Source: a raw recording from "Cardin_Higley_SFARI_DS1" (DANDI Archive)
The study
MeCP2 regulates gene expression; its loss causes Rett syndrome and its excess causes MECP2 duplication syndrome. The collection was made to compare large-scale neocortical activity in awake, head-fixed control, MeCP2 knock-down and MeCP2 overexpression mice.

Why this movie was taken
It is one recording of many, not chosen for what it shows; a male from the CRISPR knock-down group. No stimulus is listed. Dorsal neocortex, both hemispheres from above, widefield GCaMP (brighter with pooled neural activity), blood-flow corrected by the authors. Left: fluorescence, gamma 0.7. Right: dF/F against each pixel's clip mean, smoothed, black -2.7%, white +5.1%. Each pixel pools many cells. 200 frames, 0.3 s apart (3 raw frames averaged), 0 to 59.7 s, an excerpt of a longer session. Every 4th image line was used, then enlarged, so fine detail is lost. Midline and rear-vein changes are likely residual blood signal; mottling is noise. No motion or bleaching correction was added. Scale not recorded; the view may be rotated or mirrored. Wheel speed (2 s means): 0 until 28 s, 1 cm/s at 28-30 s, 0 until 36 s, then 2-15 cm/s. Face movement: 4-16 until 26 s, then 21-42.

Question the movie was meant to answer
Does cortical fluorescence change over the minute, where and when, and does any change relate to running or face movement?

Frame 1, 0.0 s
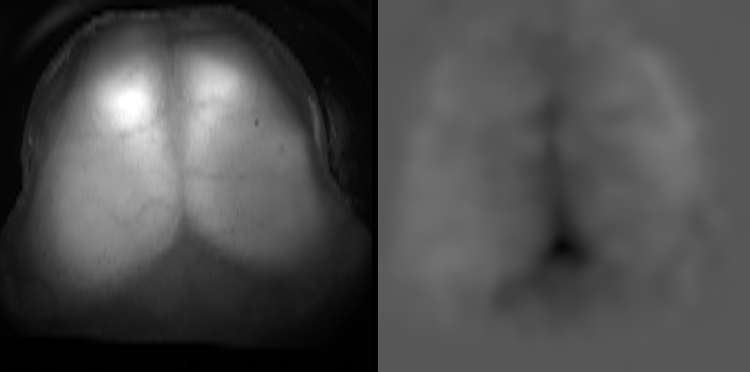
The dorsal neocortex of an awake mouse is seen from above, its two hemispheres meeting at the midline beneath the superior sagittal sinus and diverging at the rear where the large veins join. Frontal and motor areas lie ahead of somatosensory cortex, with visual and retrosplenial areas behind. When neurons fire, calcium enters them and GCaMP brightens, so each pixel reports the pooled activity of many cell bodies and processes, slowed by the indicator. In other awake mice, running and facial movement accompany broad cortical activation, driven partly by motor and sensory signals and partly by arousal through acetylcholine and noradrenaline. This animal's MeCP2 is knocked down, and the recording can show how its cortex behaves from stillness into running, though one animal cannot isolate the effect of MeCP2.

The mouse is now still, with low face movement, and most of the cortex sits near its clip average; the lateral cortex is slightly above it, more clearly in one hemisphere. The bright frontal patches in raw fluorescence probably reflect indicator expression or optics as much as activity, since they do not stand out in dF/F. The strong deficit along the midline and at the venous junction is probably residual blood signal, not silenced neurons.

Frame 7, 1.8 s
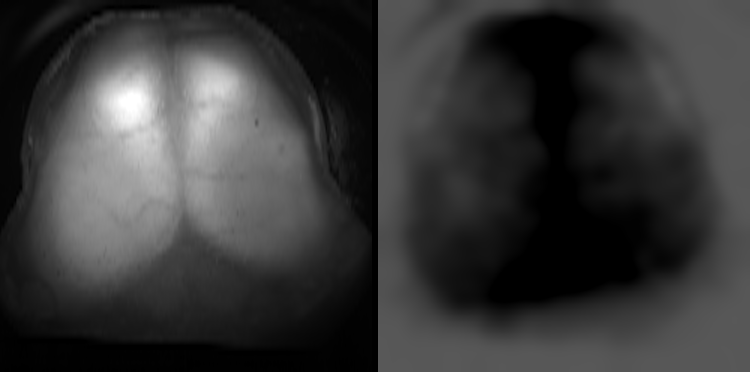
Both hemispheres dim together while the mouse stays still, which fits a brief drop in shared cortical activity during quiet wakefulness. Frontal and central cortex have already lost more than 1% by 0.6 s. Retrosplenial and parietal cortex, which changed less until then, fall most steeply between 0.6 and 0.9 s and, with probable visual areas, sink to 2-2.5% below average by 1.8 s. Anterolateral cortex stays closest to average, about 1% below, while frontal motor cortex ends about 1.8% below.

In other mice, ongoing cortical fluctuations are largely bilateral, most strongly near the midline (PMC6510533); callosal, thalamocortical and neuromodulatory inputs probably move many neurons together. Fewer spikes let calcium be pumped out, and GCaMP then dims over a few hundred milliseconds. The wheel was still and no running change can explain the drop.

The deficit also widens outward from the midline sinus and rear veins at the same time, so incompletely corrected blood signal probably contributes, especially there. Below the clip mean does not mean silent, because that mean includes the later running.

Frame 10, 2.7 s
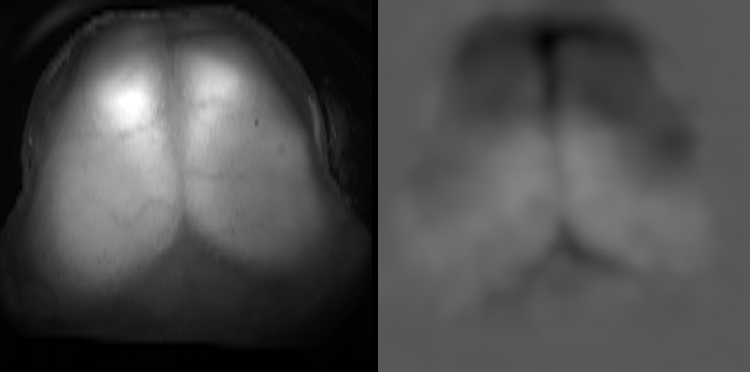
Activity rebounds in both hemispheres, strongest in the medial and posterior cortex that had sunk furthest. Little changes up to 2.1 s; recovery starts by 2.4 s, and the largest step comes by 2.7 s, when retrosplenial, medial parietal and probably visual areas rise to roughly 0.5-1% above their clip mean. Frontal and motor cortex, with part of the anterolateral cortex, stay below average, so the gradient has reversed and this is not one uniform upswing.

A posterior-medial network was probably re-engaged through shared thalamic and long-range cortical inputs, and renewed spiking refilled its neurons with calcium. The wheel is still and face movement is in its low range, so running cannot explain it; a small twitch or arousal change could.

The sinus and rear veins recover in the same step but stay below average, as residual blood signal would, so speed alone cannot separate neurons from vessels here. The matching step between frontal and posterior cortex on both sides, extending well lateral of the veins, is the better evidence for a neural network.

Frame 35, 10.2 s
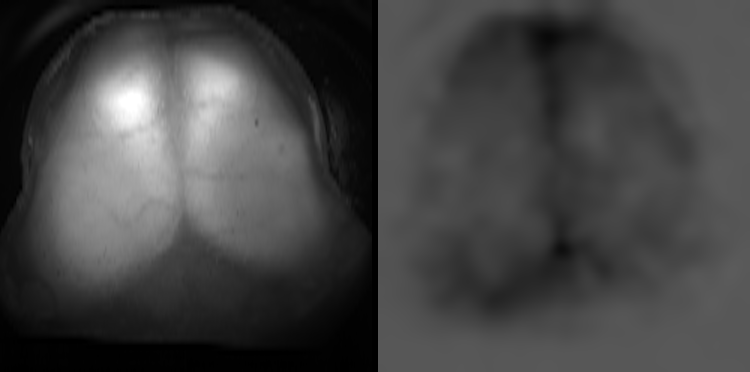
The posterior-medial activation proves brief, but its pattern returns within the next seconds. By 3.3 s retrosplenial, parietal and visual areas are back about 1% below their mean, while already-low frontal cortex changes less, so the front-to-back contrast fades. Most cortex is near average from 4.8 to 6.0 s, when a small lateral patch on each side, probably whisker or mouth somatosensory cortex, brightens; at 5.7 s it reaches about 2% in one hemisphere and 0.7% in the other. A shared trough near 1.5% follows at 7.2 s. At 8.4 s central, parietal and visual cortex jump to average or slightly above while frontal cortex stays about 1% below, repeating the 2.7 s arrangement in a single sample. Another dip at 9.3 s has partly recovered by 10.2 s.

The mouse remains still with little face movement, so these swings are not tied to running. They fit fluctuating thalamic, callosal and arousal-related drive, with brief twitches possible behind the lateral patches.

The sinus and rear-vein deficits broaden toward 7.2 s and are small again by 10.2 s, deepening largely with the cortex and not clearly after it. Residual blood signal could therefore deepen the troughs, especially near the midline.

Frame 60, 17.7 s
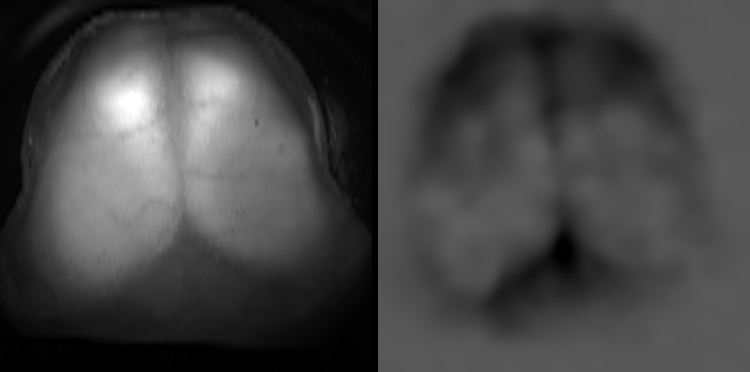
While the mouse stays still, lateral cortex is activated repeatedly and briefly, and frontal and posterior cortex end in opposition. Central, parietal and lateral cortex rise to just above average at 11.4 s; a lateral patch lingers in one hemisphere to 11.7 s, and its counterpart brightens at 12.3-12.6 s. By 13.8 s a band of anterolateral cortex on each side, probably lateral motor and orofacial somatosensory areas, reaches about 1-1.5% above its mean as retrosplenial, parietal and visual cortex sit 1-2% below theirs. The band has gone by 14.1 s and returns at 15.6 s. Frontal cortex sinks to almost 2% below average by 16.5 s, and at 16.8 s paired lateral patches flash, reaching about 2.4% in one hemisphere and 0.5% in the other, then vanish within 0.3 s. Posterior cortex returns to near average by 17.7 s while frontal cortex stays about 1% low.

Quiet mice make frequent whisker twitches shorter than 0.5 s (PMC10238096). Such twitches, hidden in 2 s averages of a low face signal, could drive the lateral patches; spontaneous network shifts are equally possible.

The sinus deficit is widest around 15.9-16.5 s, together with the frontal trough, so uncorrected blood absorption may exaggerate the fall in firing there.

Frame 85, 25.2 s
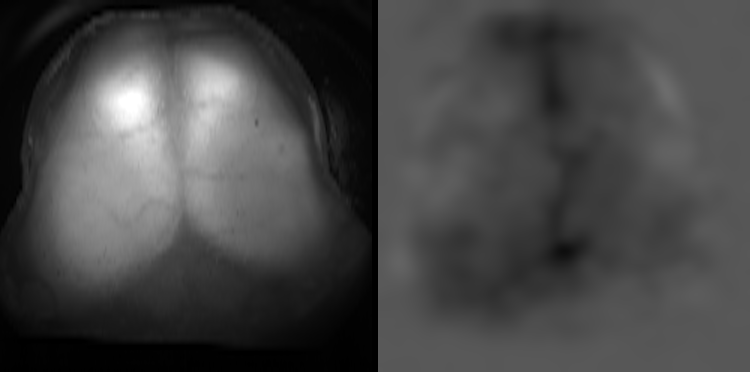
Both hemispheres pass through repeated troughs, and between them cortex switches rapidly from a lateral to a posterior-medial activation, all while the mouse is still and face movement is low. Troughs of roughly 1-2% come at 18.6 and 21.0 s. At 21.3 s lateral and anterolateral patches on both sides reach 1-1.7%, probably orofacial or whisker somatosensory cortex. By 21.9 s they have given way to the clearest resting posterior-medial activation: retrosplenial, parietal and probably visual cortex stand 1-1.5% above average with frontal cortex about 0.5% below. It is gone by 22.2 s and returns more weakly at 22.5 and 24.0 s. By 25.2 s posterior areas are just under 1% below average and anterolateral cortex is near its mean.

The posterior-medial map repeats the arrangement at 2.7 and 8.4 s, which suggests a recurring network state, probably coordinated by thalamic and long-range cortical inputs, with no need for running. A twitch could trigger the lateral phase and its aftermath the posterior one; the face averages cannot show this.

The venous deficits are broad at 18.6 and 21.0 s, with the cortical troughs, and clear sharply at 21.3 s as cortex recovers. Residual blood signal may deepen the troughs, but gives no simple account of the opposing maps at 21.3 and 21.9 s.

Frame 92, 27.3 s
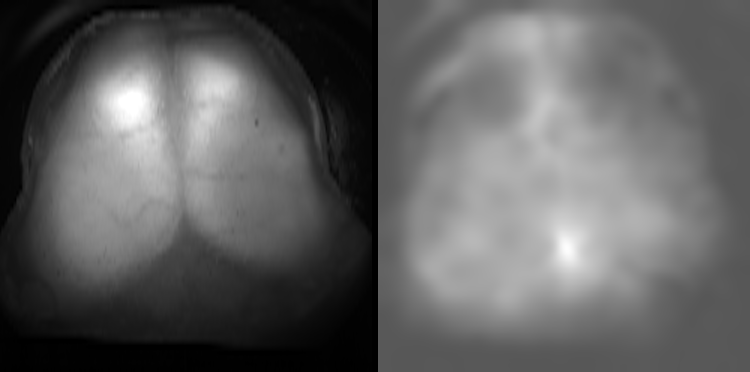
Both hemispheres switch from a shared trough into the strongest activation so far, as facial movement rises but before the wheel registers turning. Most cortex stays below average through 26.4 s and recovers only slightly by 26.7 s. By 27.0 s parietal, visual and posterior somatosensory areas are about 1% above their mean while frontal cortex is near its own; by 27.3 s most of the cortex reaches 2-3%, with frontolateral motor areas still lagging.

This fits an arousal shift accompanying facial movement, with cholinergic, noradrenergic and thalamic drive probably recruiting many neurons at once. In other mice, cholinergic and noradrenergic axons become active with whisking, which often begins seconds before walking (PMC10238096). Face movement is averaged over 2 s, so whether it leads or follows here cannot be told.

The venous confluence flips from the deepest deficit to the brightest point within 0.6 s, and a streak appears along one frontal edge, so blood-correction error or brain movement probably contributes, although surface vessels do not visibly shift sideways.

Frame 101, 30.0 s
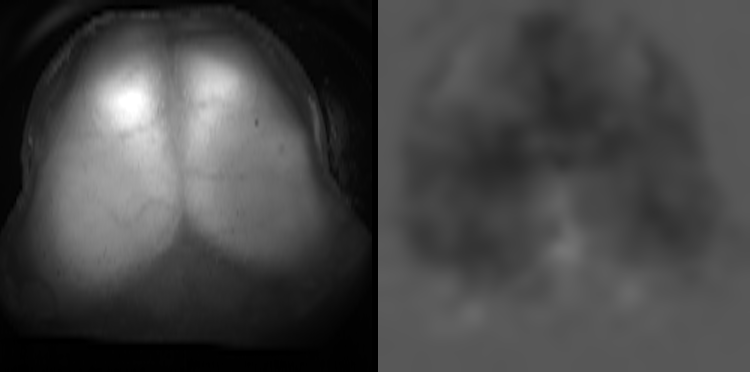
The cortex completes a broad burst of activation around a small wheel movement, then falls below its clip mean while facial movement is still high. Both hemispheres climb from 27.3 s to a peak at 27.9-28.2 s, about 4-5% above average in central, parietal and retrosplenial cortex and 2.5-3.5% in frontal, lateral and visual cortex. It includes a pair of strong patches beside the midline, probably limb or trunk sensorimotor cortex. Limb feedback and motor drive could add to a shared arousal input there, but the 2 s wheel average cannot place the movement's onset exactly, and most of the rise falls before the first bin with wheel movement.

Most areas drop to 2-2.8% by 28.8 s, and anterolateral cortex stays raised longest, perhaps through continuing orofacial input. By 30.0 s nearly all cortex is 0.5-1% below average, so fluorescence does not simply track face movement. Drive probably waned or adapted as calcium was cleared.

The sinus and rear veins saturate at 27.9-28.2 s, and the rear confluence stays bright through 29.4 s, outlasting the cortex. Vessels hold no cortical neurons, so residual blood signal or brain movement probably inflated the peak, especially medially.

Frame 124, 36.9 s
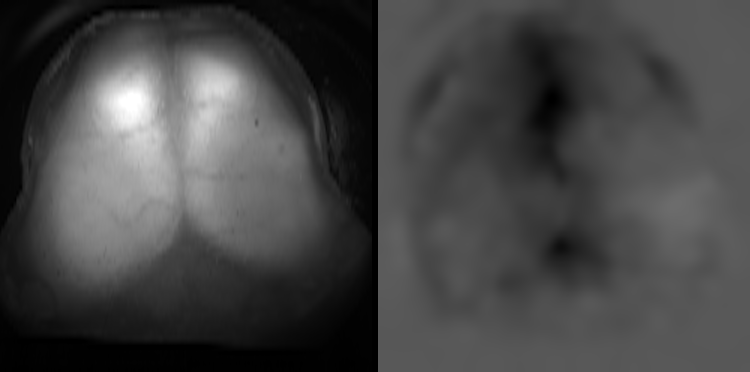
Both hemispheres alternate between shared dips and modest rises while the face stays active and the wheel is still, so cortical activity again fails to track face movement steadily. The trough deepens to about 1.5% below average at 30.6-30.9 s and reverses by 31.5 s, when central and posterior cortex reach up to about 1%. A central patch in one hemisphere, probably limb or trunk somatosensory cortex, then stands out at nearly 2% at 31.8 s and again at 34.5 s. Frontal and anterolateral cortex lead at 33.0 s, at close to 1% on both sides. By 35.7 s central cortex is about 1% below average, and small posterior rises follow at 36.0 and 36.6 s. Intermittent whisker, jaw or postural input on top of fluctuating arousal could drive such shifting patterns; a one-sided patch fits a movement of one limb or side.

The 32.4 s rise is poor evidence of firing alone: the rear veins brighten most, to about 4%, tissue behind the neocortex brightens too, and frontal margins change sharply. Blood-correction error or brain movement probably contributes.

Running starts in the 36-38 s wheel bin, yet at 36.9 s lateral cortex is only near average and the midline and venous confluence are deeply negative. No broad activation has appeared by then, though running's exact onset is unresolved and indicator lag could delay it.

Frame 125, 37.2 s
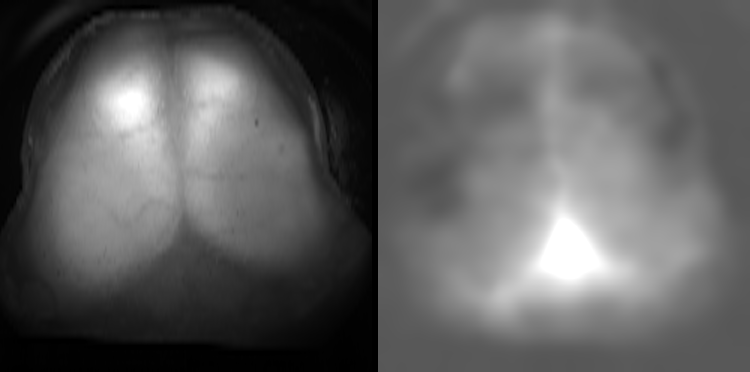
Both hemispheres brighten within 0.3 s, near the start of running, but much of this step may not be neuronal firing. Central, parietal and posterior cortex go from slightly below average to roughly 1.5-2.5% above it, more in one hemisphere, while parts of frontal motor cortex and a lateral patch in one hemisphere stay near their means. Arousal-related cholinergic and noradrenergic input, joined by limb feedback, could recruit posterior and medial neurons in this way as the mouse begins to run.

The largest change, however, is at the rear venous confluence, which goes from a deep deficit to beyond 5%, and the sinus also reverses. Tissue behind the neocortex brightens as well. Vessels contain no cortical neurons, so running probably upset the blood correction or moved the brain, much as at 27.3 s; surface vessels do not visibly shift sideways. In other mice, even calcium-insensitive GFP brightens by about 1% at locomotion onset under two-photon imaging, mainly through changing blood absorption (PMC12119086). The modest rise in cortex away from the vessels is the better candidate for real activity.

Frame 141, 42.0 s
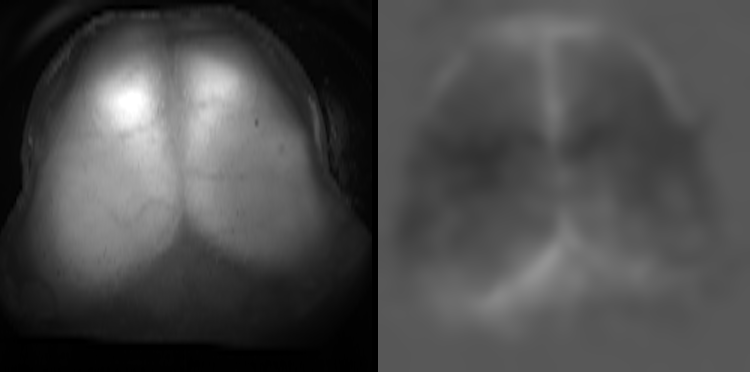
Running onset brings broad but transient cortical activation. Central, parietal and retrosplenial cortex climb to about 3.5-5% above average at 37.8 s, while anterolateral and lateral cortex reach only 1-2.5%. The rise at 37.2 s therefore persisted and grew, which supports real activity beneath the artifact. Patches beside the midline, probably limb or trunk sensorimotor cortex, strengthen as at 28.2 s, and probable visual cortex peaks a little later, near 3.5-4% at 38.4 s. By 39.0 s most cortex is back near average, although the 38-40 s bin holds the fastest running of the clip.

Arousal and limb feedback probably drove this onset burst, and adaptation or inhibition may then have reduced firing. In other mice, widespread activation at voluntary walking onset also diminishes during steady walking (PMC10120783), and voltage in primary visual cortex rises at running onset and then falls (PMC5883328). Central and parietal cortex recover to 1.5-2% at 40.2 s, then fall to about 1% below average by 41.7 s, deeper in one hemisphere; at 42.0 s central and anterolateral areas are still lowest.

The rear confluence saturates through 38.7 s, fades by 39.6 s as the frontal sinus peaks, and brightens again at 40.2 and 41.1-41.7 s. Residual blood signal or movement thus probably inflated the peaks, and running-related vessel dilation could deepen the later dip.

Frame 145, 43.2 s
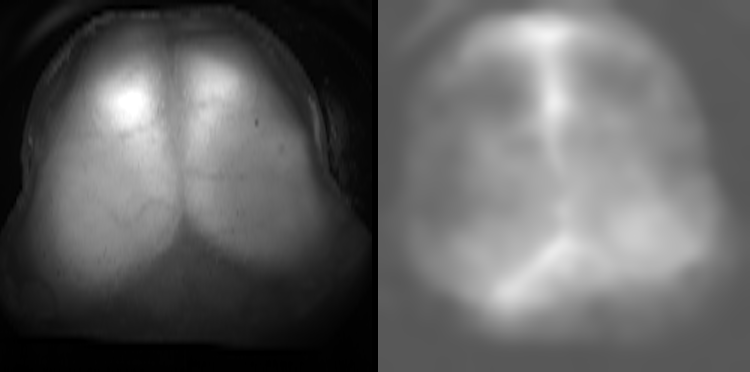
Cortical activity surges again while the mouse is already running, so the dip after running onset was a pause in drive and not a lasting suppression. Both hemispheres stay below average through 42.3 s and recover to just under it by 42.6 s. They then rise faster, to slightly above average at 42.9 s and about 1-2.5% by 43.2 s. Posterior cortex gains most: a patch in one hemisphere, probably visual cortex, reaches roughly 3%, while its counterpart rises less and frontal motor patches lag near 1%.

In other mice, primary visual cortex depolarizes at the start of a running bout and then hyperpolarizes (PMC5883328), so running alone would not predict a surge this late. A renewed burst of cholinergic, noradrenergic or thalamic drive, perhaps with a change in gait, could act here; the 2 s wheel averages cannot tell.

The sinus and rear vein brighten steeply alongside, to about 4-5%, so movement or residual blood signal probably inflates the rise. The posterior patch is centred away from the main veins and is better evidence of neuronal firing, although its one-sidedness could be partly artifact.

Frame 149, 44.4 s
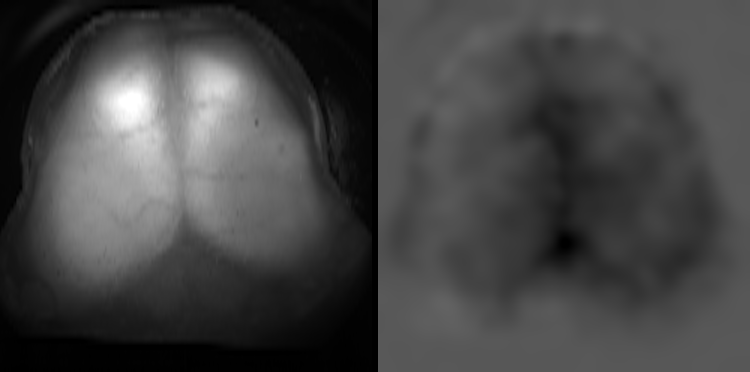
The running-associated surge peaks at 43.5 s and ends within a second, so sustained running again does not hold the cortex in a raised state. Posterior cortex, probably including visual areas, reaches about 3-4% above its mean, while frontal motor patches reach about 1.5-2%. The posterior response, first stronger in one hemisphere, is nearly matched on both sides by 43.8 s, which fits a shared thalamic or arousal-related drive better than a one-sided event.

Most cortex then declines to about 1% above average by 44.1 s, as expected if drive wanes and neurons clear calcium. The next step is different: within 0.3 s most cortex falls to 0.5-1% below average, and the venous confluence swings from bright to the deepest deficit. Narrow deficits also appear along both frontolateral margins at 44.1 s. Blood-correction error or brain movement therefore probably exaggerates this last drop, although surface vessels do not visibly shift sideways, and it should not be read simply as sudden cortical inhibition.

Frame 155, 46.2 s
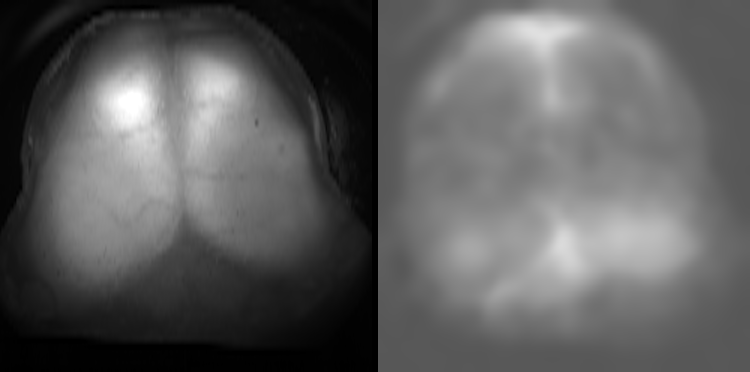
Posterior cortex is activated again during running, after a low period of about 1.5 s. At 44.7 s posterolateral areas, probably including visual cortex, are still about 1% below their mean; they recover to near average by 45.3 s and dip again at 45.6 s. They then rise quickly on both sides, and by 46.2 s one hemisphere has a broad patch about 3% above average, while its counterpart is smaller and weaker and central cortex is near 1%. As at 43.2 s, this fits a renewed pulse of thalamic and arousal-related drive, or visual input from self-motion, reaching one side more strongly at first.

The venous confluence had already flipped from deficit to bright at 44.7 s while posterolateral cortex stayed low. That supports an artifact in the 44.4 s vessel signal, but suggests reduced firing contributed to the cortical dip. The frontal sinus and brain margin now reach about 4%, so movement or blood signal probably inflates the broad rise; the posterior patches remain the better neural evidence.

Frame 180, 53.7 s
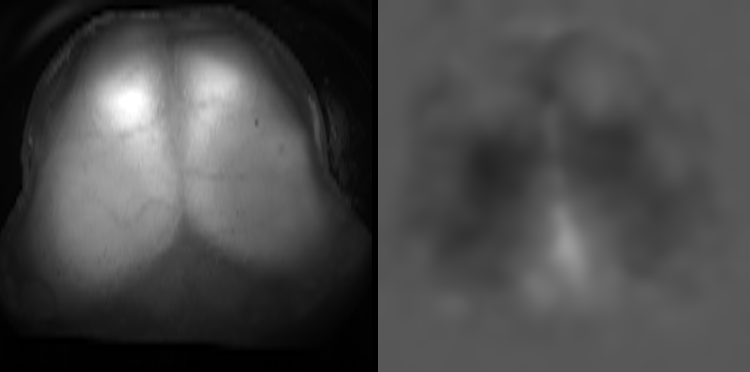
The posterior activation peaks and ends, and cortical activity then swings through a posterior dip, shared rises and a paired central dip while the mouse keeps running slowly. At 46.5 s probable visual cortex reaches about 4% in one hemisphere and nearly 3% in the other, with frontal cortex at 2.5-3%. By 47.4 s posterior cortex is near its mean, and by 48.0 s it lies 1-1.5% below on both sides while frontal cortex stays slightly above, as the wheel slows from 7 to 2 cm/s. Drive to visual areas was again brief, and less self-motion input may have followed. Shared rises of about 1-2% come at 49.8, 51.0 and 51.9 s, and the one at 51.0 s includes matching patches of probable visual cortex. By 53.7 s central cortex in both hemispheres, probably limb and trunk somatosensory or sensorimotor areas, has fallen to roughly 1-1.5% below average.

Reduced sensory or thalamic drive, or local inhibition, could lower firing there on both sides; a pause in stepping is possible, but the wheel averages cannot show it. Running-related vessel dilation could also darken these patches.

The 49.8 and 51.9 s rises are weak neural evidence because the frontal sinus and the confluence, respectively, approach or reach saturation with them. At 53.7 s the venous confluence stays about 2% above average, so the central dip does not simply follow the large veins.

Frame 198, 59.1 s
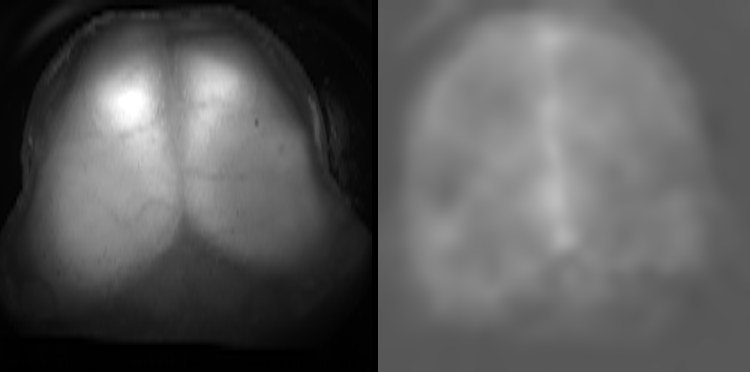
The central dip clears and the running cortex moves through two modest rises as its running speeds up again. By 54.3 s central areas have recovered in both hemispheres, and parietal, retrosplenial and probably visual cortex reach about 1-2%, beside a midline strip that brightens too. That short dip fits a brief loss of sensory or thalamic drive better than lasting inhibition. Much of the cortex reaches about 1-1.5% at 55.8 s, stays near or just above average from 57.0 to 58.2 s, and rises to about 1-2% at 58.8-59.1 s, first more strongly in one hemisphere, possibly through renewed arousal-related input as the wheel reaches 13 cm/s.

At 56.4-56.7 s the venous confluence and frontal sinus fall into a deep deficit that spreads over one hemisphere's medial and posterior cortex, while the other hemisphere's lateral and posterior cortex stays slightly raised. It has mostly cleared by 57.0 s, so blood-correction error or brain movement is likelier than one-sided silencing. The final rise is also uncertain, because the sinus reaches about 2.5% and the margins brighten with it.

Across the minute, bursts accompany movement onsets, but smaller swings occur at rest and running sustains no steady plateau.

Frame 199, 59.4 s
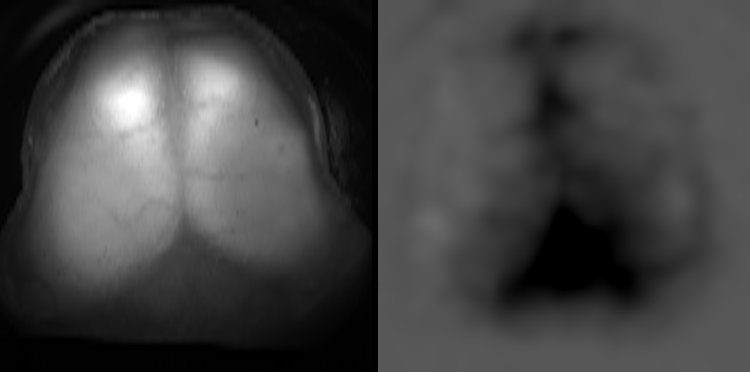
The broad rise at 59.1 s collapses within 0.3 s, and most of this drop is probably not neurons falling silent. Most cortex goes from about 1-2% above its mean to slightly below it, and medial areas fall to roughly 1-2% below, further in one hemisphere. The largest change is at the rear venous confluence, which turns from above average to beyond the -2.7% limit, while the frontal sinus reverses too. Vessels hold no cortical neurons, so a blood-correction error or brain movement during running is likeliest, as at 44.4 and 56.4 s; surface vessels show no visible sideways shift.

Lateral cortex, farther from the large veins, falls less: posterolateral patches on both sides stay near or slightly above average. Some waning of arousal-related or thalamic drive may lie underneath, but retrosplenial and medial visual activity cannot be judged beside so strong a vessel signal. The sudden reversal also weakens the 59.1 s rise as evidence of renewed firing.

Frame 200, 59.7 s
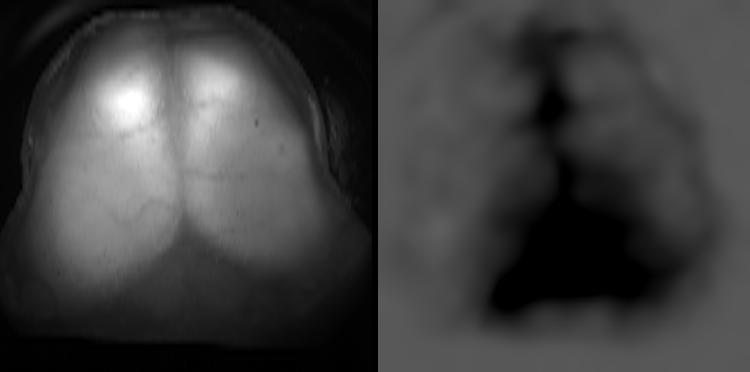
The blood-related deficit deepens and spreads as the clip ends, while lateral cortex changes much less. From the venous confluence it now extends forward along the sinus and outward over retrosplenial and probably medial visual cortex, reaching farther into one hemisphere, where nearly half of these areas is below -2.7%. The frontal sinus also darkens further. Lateral cortex sits 0.3-0.7% below its mean, and the small raised patches of 59.4 s have mostly faded.

A loss graded outward from the large veins fits uncorrected blood absorption or brain displacement better than a cortical network falling silent. Because it grew over two steps with no visible sideways shift of surface vessels, a change in venous blood or its correction during running is the simpler reading. Waning arousal or thalamic drive could explain the slight lateral fade, but medial activity cannot be read here. The mouse ends the clip running, at 13 cm/s on average over the last 2 s, without broad activation, so running again does not guarantee a raised cortical signal.

